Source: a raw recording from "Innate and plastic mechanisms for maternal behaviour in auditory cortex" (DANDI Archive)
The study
Mouse pups away from the nest emit ultrasonic distress calls, and virgin females can learn to retrieve them while co-housed with a mother and litter. The authors imaged auditory cortex of female mice during pure tones, recorded pup calls and tempo-morphed calls, to ask how much of the sensitivity to calls is innate and how experience and oxytocin shape it.

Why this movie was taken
It is one of many recordings comparing mothers, naive virgins and pup-experienced virgins; it was not chosen for what it shows. Lactating mother M001 (C57BL/6), left auditory cortex in vivo, two-photon imaging of a calcium indicator (type not recorded) in excitatory neurons; a cell brightens as calcium rises with firing. Three prototypical calls (71b, j6a, 61f; most common interval between syllables) were played, but sound times are not stored, so no brightening can be tied to a call. One grey panel, 230 frames at about 3.9 per second, 0 to 58.62 s, an excerpt of raw frames 217-450 of 1220. A 5-frame (1.3 s) running mean and slight smoothing blur fast changes; fine flicker is photon noise. Fixed contrast, no motion or bleaching correction. Scale unknown; the picture may be rotated or mirrored.

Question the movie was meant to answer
Which excitatory neurons, if any, change their calcium signal while prototypical pup calls are played to a mother, and how?

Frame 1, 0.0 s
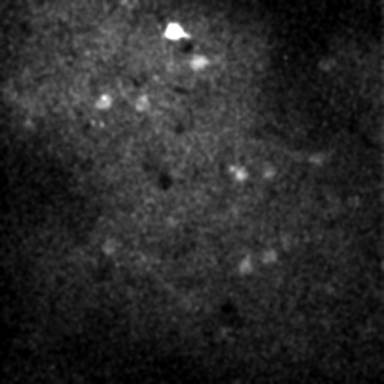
Excitatory neurons of a mother's left auditory cortex make up this field, probably in the upper layers, with their dendrites and axons woven into a faintly glowing neuropil. When such a neuron fires, voltage-gated channels admit calcium, which binds the indicator and brightens the cell; pumps and buffers then clear it, usually over a second or so. Sound reaches these cells through the thalamus and through local recurrent connections, while inhibitory neurons, which are not labelled here, keep responses sparse. The experiment asks which cells respond to three pup calls. In other work, maternal experience and oxytocin shift the balance of excitation and inhibition and improve cortical responses to such calls.

At this moment about a dozen cell bodies stand out from the neuropil, and most neurons presumably sit near baseline, too dim to separate from it. One neuron saturates the display and shows the stub of a process; it may be firing strongly, or may simply hold much indicator or be unhealthy with chronically high calcium. A neighbouring cell and a close pair in mid-field are moderately bright. The small round dark gaps are probably blood vessels in cross-section, and the broad dark flank may be shadowed by a surface vessel or poorly labelled. One frame cannot separate activity from expression; only changes over time can.

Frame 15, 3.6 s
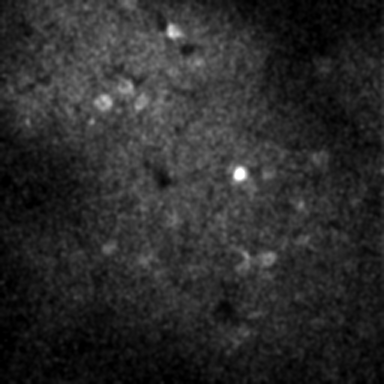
Several neurons first brighten together, then go separate ways, so activity here is partly shared and partly individual. Both members of the mid-field pair, the cell beside the upper-left neuron and, more weakly, a lower cell all rise to a peak near 1.3 to 1.5 s. Common input could cause this, although a slight field-wide brightening at the same time also allows a shift of the imaging plane. The brighter mid-field neuron reaches saturation and stays there through 3.6 s, while its partner falls back to baseline. A burst followed by continued firing would explain that better than one brief discharge, although slow indicator clearance would prolong it. Meanwhile the neuron that began saturated starts to dim after about 2 s, and its neighbour nearly sinks into the neuropil. That would fit calcium being cleared as firing wanes, and makes the earlier idea of fixed high indicator or chronic calcium overload less likely.

By 2.3 s another neuron emerges beside two already visible cells, its bright cytoplasm ringing a dark nucleus that probably excludes the indicator. However, the presumed vessel gaps also change, and one lower cell becomes a crescent, so the tissue probably moved in depth. The gradual losses and the new ring are therefore weaker evidence for activity than the mid-field cell's sustained rise.

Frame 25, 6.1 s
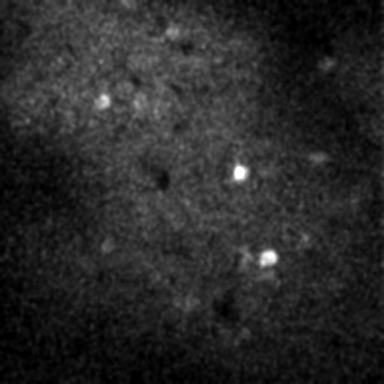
A second neuron now probably fires strongly: the lower cell beside the crescent begins brightening by 4.1 s, approaches saturation by about 4.9 s and holds there to 6.1 s. Its rise over roughly a second, blurred by averaging, fits calcium entering during a train of spikes. A thin process ending next to its soma brightens just ahead of it, from about 3.8 s, and at 4.1 to 4.6 s can be traced back as a fine neurite toward the mid-field. It then fades by 6.1 s while the soma stays bright. If it is this cell's dendrite, its small volume could clear calcium sooner; however, a nearby vessel gap darkens over the same period, so the process may simply leave the focal plane. The crescent I took for a cell body is probably partly this process.

The mid-field neuron remains saturated, which favours sustained firing or a lasting high calcium load. The cell by the upper vessel gap keeps dimming and the newly emerged ring fades, so these neurons do not rise together, though depth movement still weakens the evidence from the fading cells.

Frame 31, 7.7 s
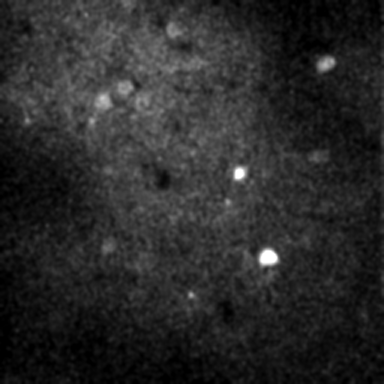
A third neuron probably joins the active set. The cell lying alone in the dark region beyond the upper vessel gap brightens steadily from about 6.5 s to 7.7 s, while its faint neighbour further down changes little. A brightening confined to one soma fits calcium building up during its own spike train better than a shared rise, and it shows that this dark region holds at least some labelled, responsive neurons. The lower neuron fills out to full saturation, so its calcium is probably still climbing or being held up by continued firing. The mid-field neuron stays saturated but its bright area shrinks, perhaps as clearance begins.

In the upper cluster, the ring-shaped neuron that emerged at 2.3 s and faded brightens again from 7.2 s, while its brighter neighbour loses peak intensity and looks broader. Small puncta appear at several separate sites over the same period, possibly dendrites or axons in cross-section. With vessel gaps again changing, a depth shift could explain these changes and the mid-field cell's shrinkage.

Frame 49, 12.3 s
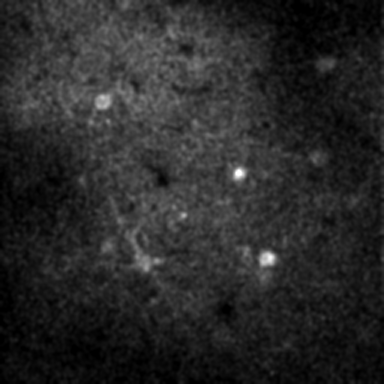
The active neurons now appear to be winding down at different times, while a branched structure lights up elsewhere. The dim upper-cluster cell peaks as a bright ring at 8.4 s and is already fainter by 10.0 s, a rise and fall that fits a short burst followed by calcium clearance. The lone cell in the dark region fades more gradually. The lower neuron dims mainly after 10.8 s, suggesting its firing has slowed; a short process beside it brightens at 10.0 s and then fades. The mid-field neuron stays saturated until about 11.5 s, so its earlier shrinkage was probably not the start of clearance.

Between 11.5 and 12.3 s, an irregular node with forked processes appears. It may be dendritic branches filling with calcium during a local dendritic spike or back-propagating spikes, perhaps from a neuron whose soma lies at another depth. However, vessel gaps sharpen and an upper cell nearly vanishes at the same time, so tissue movement may have brought it into focus.

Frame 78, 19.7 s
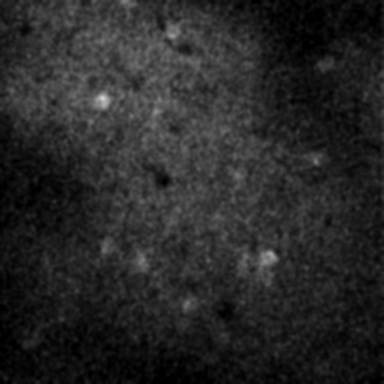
The most active neurons now return toward baseline, leaving dimmer cells and no shared burst. The mid-field neuron loses its long-held calcium in steps: it dims to about 14.1 s, partly recovers as a compact bright spot at 15.4 to 15.9 s, drops sharply by 17.2 s and almost merges with the neuropil by 19.7 s. A few more spikes followed by clearance could explain the brief recovery, but the compact spot may also mean the plane moved relative to the soma. The lower neuron fades over about 3 to 4 s, then partly recovers at 19.7 s, perhaps through renewed firing.

The branched structure peaks near 13.6 s, and its processes disappear before its rounded base. The base is therefore probably a soma with dendrites, rather than the dendritic node I suggested; thin dendrites clear calcium faster, although a depth shift would also hide them first.

The neuron beside the upper vessel gap that was saturated at the start shows as a ring or crescent at 17.2 to 18.4 s, and a dim cell appears near the lower gap. Modest firing or refocusing could explain both.

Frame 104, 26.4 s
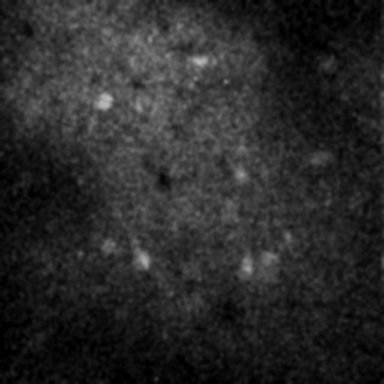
The lower neuron probably fires a second strong burst, turning its partial recovery at 19.7 s into a full calcium transient. Its soma saturates by 20.7 s, stays there at 22.0 s, then decays over about 4 s to a faint patch. The fast rise and slower decline fit spike-driven calcium entry followed by clearance. The thin neurite ending beside it, seen at its first burst, lights up again at 20.7 s along the same curved path and is mostly gone by 22.0 s. That repeat makes it more likely to be the lower neuron's own dendrite, but its stub lines up with the neighbouring cell's tip, so it may belong there.

As the lower neuron declines, that neighbour and the branched cell seen near 13 s both peak near 25.3 s, each with a tapering process like a pyramidal cell's dendrite, and partly fade by 26.4 s. A small tapering body near the lower neuron and the surrounding neuropil brighten with them. Shared input could explain this local coincidence, but so could a depth shift. The close neighbour of the neuron that began saturated, beside the upper vessel gap, brightens at 22.0 s and again at 26.4 s, while the upper-left neuron stays moderately bright, so activity remains sparse and staggered.

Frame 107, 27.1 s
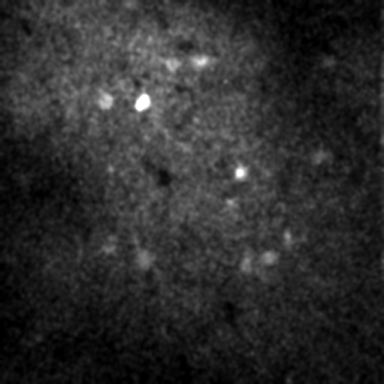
Two neurons probably start firing together, the closest this field has come to coincident activity, just as the tissue moves. The cell next to the moderately bright upper-left neuron goes from barely visible at 26.4 s to a ring, brightest on one side, at 26.6 s, then saturates by 27.1 s. Its ring shape fits indicator confined to cytoplasm around a dark nucleus, and the saturation soon hides that nucleus. A compact mid-field cell, at the place of the one that held calcium earlier, nearly doubles over the same frames. The 1.3 s averaging would turn even an abrupt burst into such a ramp, so the true onsets may be faster.

From about 26 s the whole field slides sideways by up to roughly a seventh of a cell body, and neuropil over most of it brightens by about 10 to 18%. A body movement or a change of arousal could therefore be the shared drive, as could auditory or recurrent input. In other work, a subset of excitatory neurons in mouse auditory cortex follows brief whisker twitches, which sounds can also trigger (PMC13326863). The upper-left neuron hardly changes, so the shift alone is a poor explanation for its neighbour's surge. It could still explain weaker changes: a dim cell emerges beside the upper vessel gap as that gap darkens.

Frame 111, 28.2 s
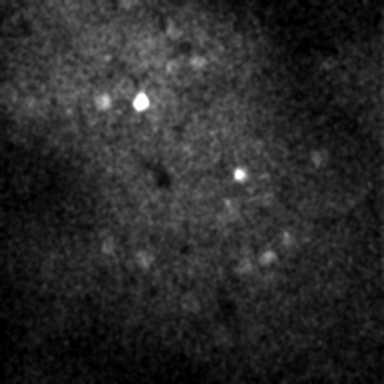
The two neurons that rose together now hold high calcium for about another second, which fits continued firing or clearance too slow to show yet. The upper-left neuron's neighbour stays saturated, and its bright soma widens until about 27.6 s and then levels off, so calcium probably kept rising briefly after the display reached its limit. A short stub at its top, perhaps the base of a dendrite, shows from 27.4 s and is weaker by 28.2 s. The mid-field neuron stays compact and bright.

The two cells beside the upper vessel gap instead fade steadily, the brighter one losing most of its peak by 28.2 s. Clearance after a brief burst would explain this, but faint straight neurites appear near the mid-field neuron and a dim ring emerges lower down, so the plane may have shifted slightly. The two bright somata persist regardless, which supports real activity in them. No further neuron clearly joins.

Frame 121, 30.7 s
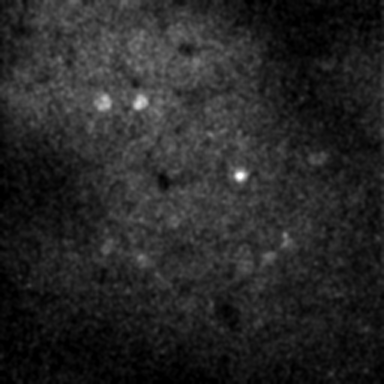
The two neurons that rose together now part ways, so any shared drive did not keep them active equally. The upper-left neuron's neighbour is clearing its calcium: its soma stays saturated until about 28.9 s, dims from 29.4 s, and by 30.7 s has lost about half its signal and is only slightly brighter than the upper-left neuron. Its patchy interior becomes visible again, perhaps because the nucleus excludes indicator. Such a decay fits pumps removing calcium after firing slows or stops. The mid-field neuron instead dims only slightly and stays compact, as in its earlier long plateau, so it probably keeps firing or clears calcium slowly.

The upper-left neuron keeps the same brightness throughout, so nothing suggests that it has begun firing. The central vessel gap becomes more compact as the tissue slides back toward its earlier position, so a small depth shift is also possible. The cells beside the upper vessel gap sink into the neuropil and most lower cells dim; no new neuron clearly becomes active.

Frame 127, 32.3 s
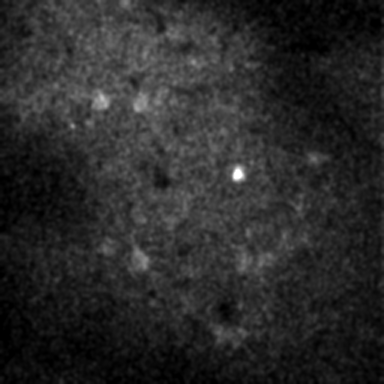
The mid-field neuron still holds the field's highest calcium and may be firing afresh, but the tissue probably moved too. Its soma dims slightly to 31.2 s, then from 31.5 s becomes brighter, larger and tapered at one end. Renewed spiking would raise calcium this way over less than a second. Yet the upper vessel gap fades while another dark gap opens nearby, the central gap turns diffuse, and the bright cells shift slightly together, so the plane may simply cut this soma nearer its middle.

The same caution applies to the lower branched cell, whose soma broadens from 31.5 s and shows a tapering process at the place where it brightened near 13 s and 25 s, and to a faint patch emerging beyond the lower vessel gap by 31.7 to 32.3 s. Across from that cell, a small tapering structure brightens briefly near 31.5 s and fades by 32.3 s. The upper-left neuron's neighbour keeps dimming, continuing its earlier calcium clearance, while the upper-left neuron itself stays unchanged.

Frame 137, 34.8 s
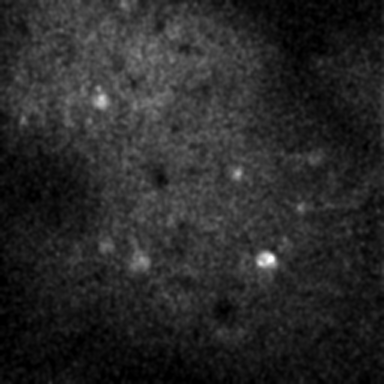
The lower neuron that burst near 5 s and 20 s becomes the most active cell again while the mid-field neuron finally clears its calcium. At the same place as before, its faint patch becomes a ring open on one side by 32.8 s, fills in by 33.5 s and stays near saturation to 34.8 s. Spike-driven calcium entry into cytoplasm around a nucleus fits this rise. Its third burst starts about 13 s after the second, which had followed the first by about 15.6 s, so this cell is repeatedly driven or bursts on its own. The mid-field soma holds until about 33.0 s, then fades over nearly 2 s, as expected if firing stops and pumps catch up.

At 32.8 to 33.5 s, a spot at the upper-left neuron's tip, a nearby punctum, a V-shaped neurite and a process below the lower neuron all show, then weaken. These could be dendrites briefly loaded with calcium, but the central vessel gap changes shape too, so a transient depth shift is equally plausible. The lower neuron outlasts these changes, favouring real firing. The neurite that lit up beside it in its earlier bursts does not appear. The upper-left neuron's neighbour sinks into the neuropil.

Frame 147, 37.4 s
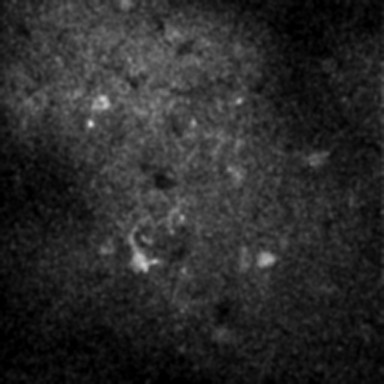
The branched lower cell shows its dendrites again, either because calcium is rising in them or because the plane has moved into them. Its soma is a faint patch until 35.6 s, then from 36.1 s sharpens and brightens by about half as a main process appears. By 36.9 s that process forks, and a short side branch leaves the soma, the same tree that appeared near 13 s; by 37.4 s it curves around a dark gap, probably a vessel. Back-propagating spikes could load soma and dendrites together. However, fine neurites and puncta emerge elsewhere, the central vessel gap widens, and the upper-left neuron changes from a solid spot to a ring around its nucleus. Tissue movement in depth is therefore the likelier main cause, though some firing remains possible.

The lower neuron leaves saturation from about 35 s and fades to roughly a third of its peak signal by 37.4 s, consistent with calcium clearance, and the mid-field cell disperses into a faint patch. Both losses may be exaggerated by the same shift.

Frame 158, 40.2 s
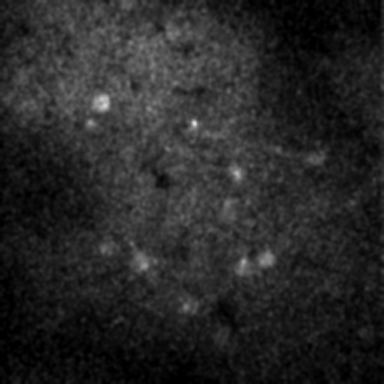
The upper-left neuron now probably fires strongly for the first time in this movie, after holding a steady moderate signal. Its ring fills in and approaches saturation by 38.4 s, holds to about 39.2 s, then dims enough for its interior to look uneven again by 40.2 s. Calcium entering over about a second and then starting to clear fits a short spike train. The small spot beside it instead peaks near 38 s and fades while the soma is still bright, so the two do not simply move into focus together.

The branched lower cell loses its fork and most of its side branch by 38.4 s, then its main process shortens to a stub as the soma dims. Dendrites clearing first would fit, but the curved gap it followed vanishes too, which favours the depth shift I suspected.

The mid-field neuron slowly recovers a moderate signal, and a patch near it comes and goes. A separate punctum intensifies until 39.7 s, perhaps a dendrite in cross-section. Two dim lower cells emerge last, as an upper gap sharpens, so refocusing may explain them.

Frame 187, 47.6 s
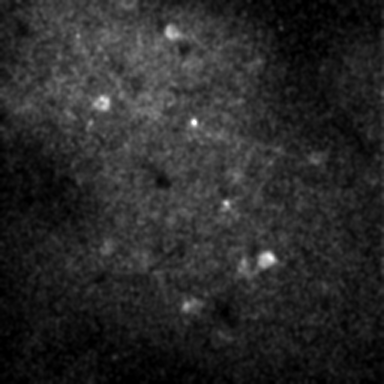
Three neurons probably fire strong bursts in close succession, so activity clusters in time without spreading to the whole field. The upper-left neuron and the cell beside the upper vessel gap, the one that was saturated at 0.0 s, start brightening by 44.0 s. The upper-left neuron saturates at 45.1 s and dims to an uneven ring, while the vessel-side cell climbs in two steps to a peak around 46.3 s and is clearly fading by 47.6 s. The lower neuron stays dim to 45.3 s, then saturates by 46.3 s around a slightly darker nucleus and remains bright. This is its fourth burst, again about 13 s after the one before. The adjacent tapering cell barely changes and the central vessel gap stays put, so calcium entry explains this surge better than refocusing. Common sound-driven or recurrent input could link the three bursts, but so could chance.

Meanwhile the mid-field neuron and the branched lower cell sink toward baseline. A cell by the lower vessel gap disappears and returns, moderately bright, by 46.3 s. The separate punctum fades, then surges between 46.3 and 47.6 s as a second one emerges; these may be dendrites transiently loaded with calcium, or shifting through focus.

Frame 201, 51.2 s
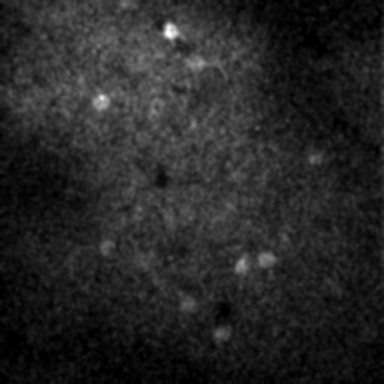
Three neurons probably fire within about a second of each other, again leaving most of the field quiet. The tapering cell beside the lower neuron, dim before, brightens from 48.1 s and peaks near 49.4 s with a short process, which fits calcium entering a pyramidal cell and its apical dendrite. The process is gone by 50.7 s while the soma fades more slowly. The cell beyond the lower vessel gap peaks at 48.9 to 49.4 s, and the upper vessel-side cell, which had been clearing its earlier burst, saturates by 49.4 s and is still bright at 51.2 s, so it can fire again within about 3 s.

The lower neuron instead keeps clearing the burst it fired at 46 s and is well below saturation by 49.4 s, so the adjacent pair is active in sequence, not together. Both puncta fade, a fine neurite by the lower gap appears only briefly, and a patch with a curved process emerges below the upper gap by 50.7 s. A depth shift may explain these, and could have contributed to the lower cells' appearance.

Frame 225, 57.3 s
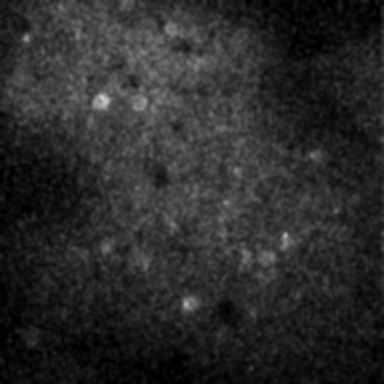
The field winds down toward baseline, with only a few neurons holding or regaining calcium, until the tissue moves again at the end. The upper vessel-side cell partly clears to about 53.2 s, brightens again at 54.3 to 55.3 s, then drops to a faint ring by 57.3 s, which fits a smaller further burst followed by clearance. The lower neuron and its tapering neighbour fade mostly by 53.2 s, and the cell beyond the lower vessel gap is nearly gone by 55.3 s. Just then the cell on the other side of that gap brightens and stays up to 57.3 s, probably through its own firing. The upper-left neuron stays moderately bright throughout.

At 57.3 s the upper-left neuron's neighbour, which burst near 27 s, reappears as a dim ring around its nucleus. This could be the start of renewed firing. However, from about 56.5 s the whole field slides by nearly a tenth of a cell body, the neuropil brightens, puncta appear at separate sites and the central vessel gap turns diffuse, so a depth shift is at least as likely and may exaggerate the vessel-side cell's final loss. Without sound times, none of these changes can be called a pup-call response.

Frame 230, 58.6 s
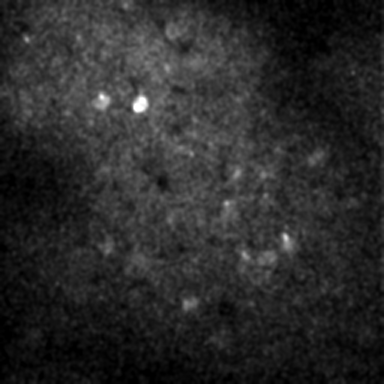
The upper-left neuron's neighbour very probably fires a second strong burst, about 31 s after its first and again just after the tissue moved. Its dim ring brightens by 57.6 to 57.9 s, saturates by 58.1 s and fills in by 58.6 s, repeating the calcium rise of its burst near 27 s. The field slides back toward its earlier position by 58.4 s while this soma keeps brightening, so spike-driven calcium entry explains it better than the depth shift I rated at least as likely in the last note. Neuropil over most of the field is brighter by roughly 8 to 19% near 57.6 s, as at the first burst, so a movement, a change in arousal or a sound could have triggered both. The upper-left neuron does not join, so adjacent cells again act independently.

A small tapering cell near the lower neuron brightens strongly to about 58.1 s, its tip reaching saturation, then eases. The neurite that accompanied the lower neuron's first two bursts reappears while that neuron stays dim, so it can enter the plane without its firing. A mid-field punctum gains a faint tail, and the cell by the lower vessel gap fades. Because that gap also weakens while the central gap becomes more compact, these smaller changes may be partly refocusing. The movie ends before the new burst clears, and no sound time can link it to a call.

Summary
Excitatory neurons in this mother's auditory cortex probably integrate thalamic and recurrent input. Firing admits calcium, which brightens the indicator, and pumps then clear it. Activity stayed mostly sparse and staggered, and no burst recruited most cells. The neuron that saturated at 0.0 s dimmed while a mid-field neuron rose by 1.3 s, alongside weaker rises in a few others, and held calcium until about 11.5 s. One lower neuron burst four times, starting near 4.4, 20, 33 and 46 s. The upper-left neuron's neighbour and the mid-field neuron rose together at 26.4 to 27.1 s; the neighbour was half cleared by 30.7 s and back near baseline by about 35 s, while the mid-field cell persisted to about 33 s. The upper-left neuron burst at 38.4 and 45.1 s. The neuron saturated at the start burst again at 44 to 46 s and 49 to 50 s, and more weakly near 54.5 s, with a few lower cells active close to the second of these bursts. The neighbour burst again at 57.6 to 58.6 s. The whole field moved near 26 to 28 s and 57 s, and movement in depth probably contributed to many weaker changes, especially in neurites.

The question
The movie answers this only partly. It shows which neurons changed calcium during the session, but not which responded to calls. The strongest cases are the lower neuron (4.4, 20, 33 and 46 s), the mid-field neuron (1.3 and 27 s), the upper-left neuron's neighbour (27 and 58 s), the cell beside the upper vessel gap (44 to 50 s) and the upper-left neuron (38.4 and 45.1 s). They typically rose within about a second and decayed over roughly 2 to 6 s, except for the mid-field plateaus. Without sound times, spontaneous, movement-related and call-driven firing cannot be separated. One mother also cannot show any effect of experience or oxytocin.

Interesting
First, the mid-field neuron held calcium for about 10 s and later about 6 s, longer than most cells. It may fire persistently or clear calcium slowly. I am fairly confident of the long signal but not its cause; display saturation hides fluctuations. Targeted electrical recording during imaging would separate these.

Second, the lower neuron burst four times at intervals of about 15.6, 13.0 and 13.1 s. It could follow a repeated input, such as the calls, or burst on its own. I am confident that it is one cell, because its soma keeps its place, but four bursts cannot establish a rhythm. Time-stamped calls and silent periods would test this.

Third, the upper-left neuron's neighbour burst twice, each time as the tissue slid and the neuropil brightened, while the upper-left neuron beside it hardly changed. Body movement or arousal may drive this cell, or a sound may have caused both: in other work some auditory cortical neurons follow brief whisker twitches, which sounds can trigger (PMC13326863). My confidence is low, because there are only two events and another recording, from a naive virgin, shows similar neuropil rises with little tissue movement. Video of the animal, sound times and a calcium-insensitive structural marker would distinguish these explanations.

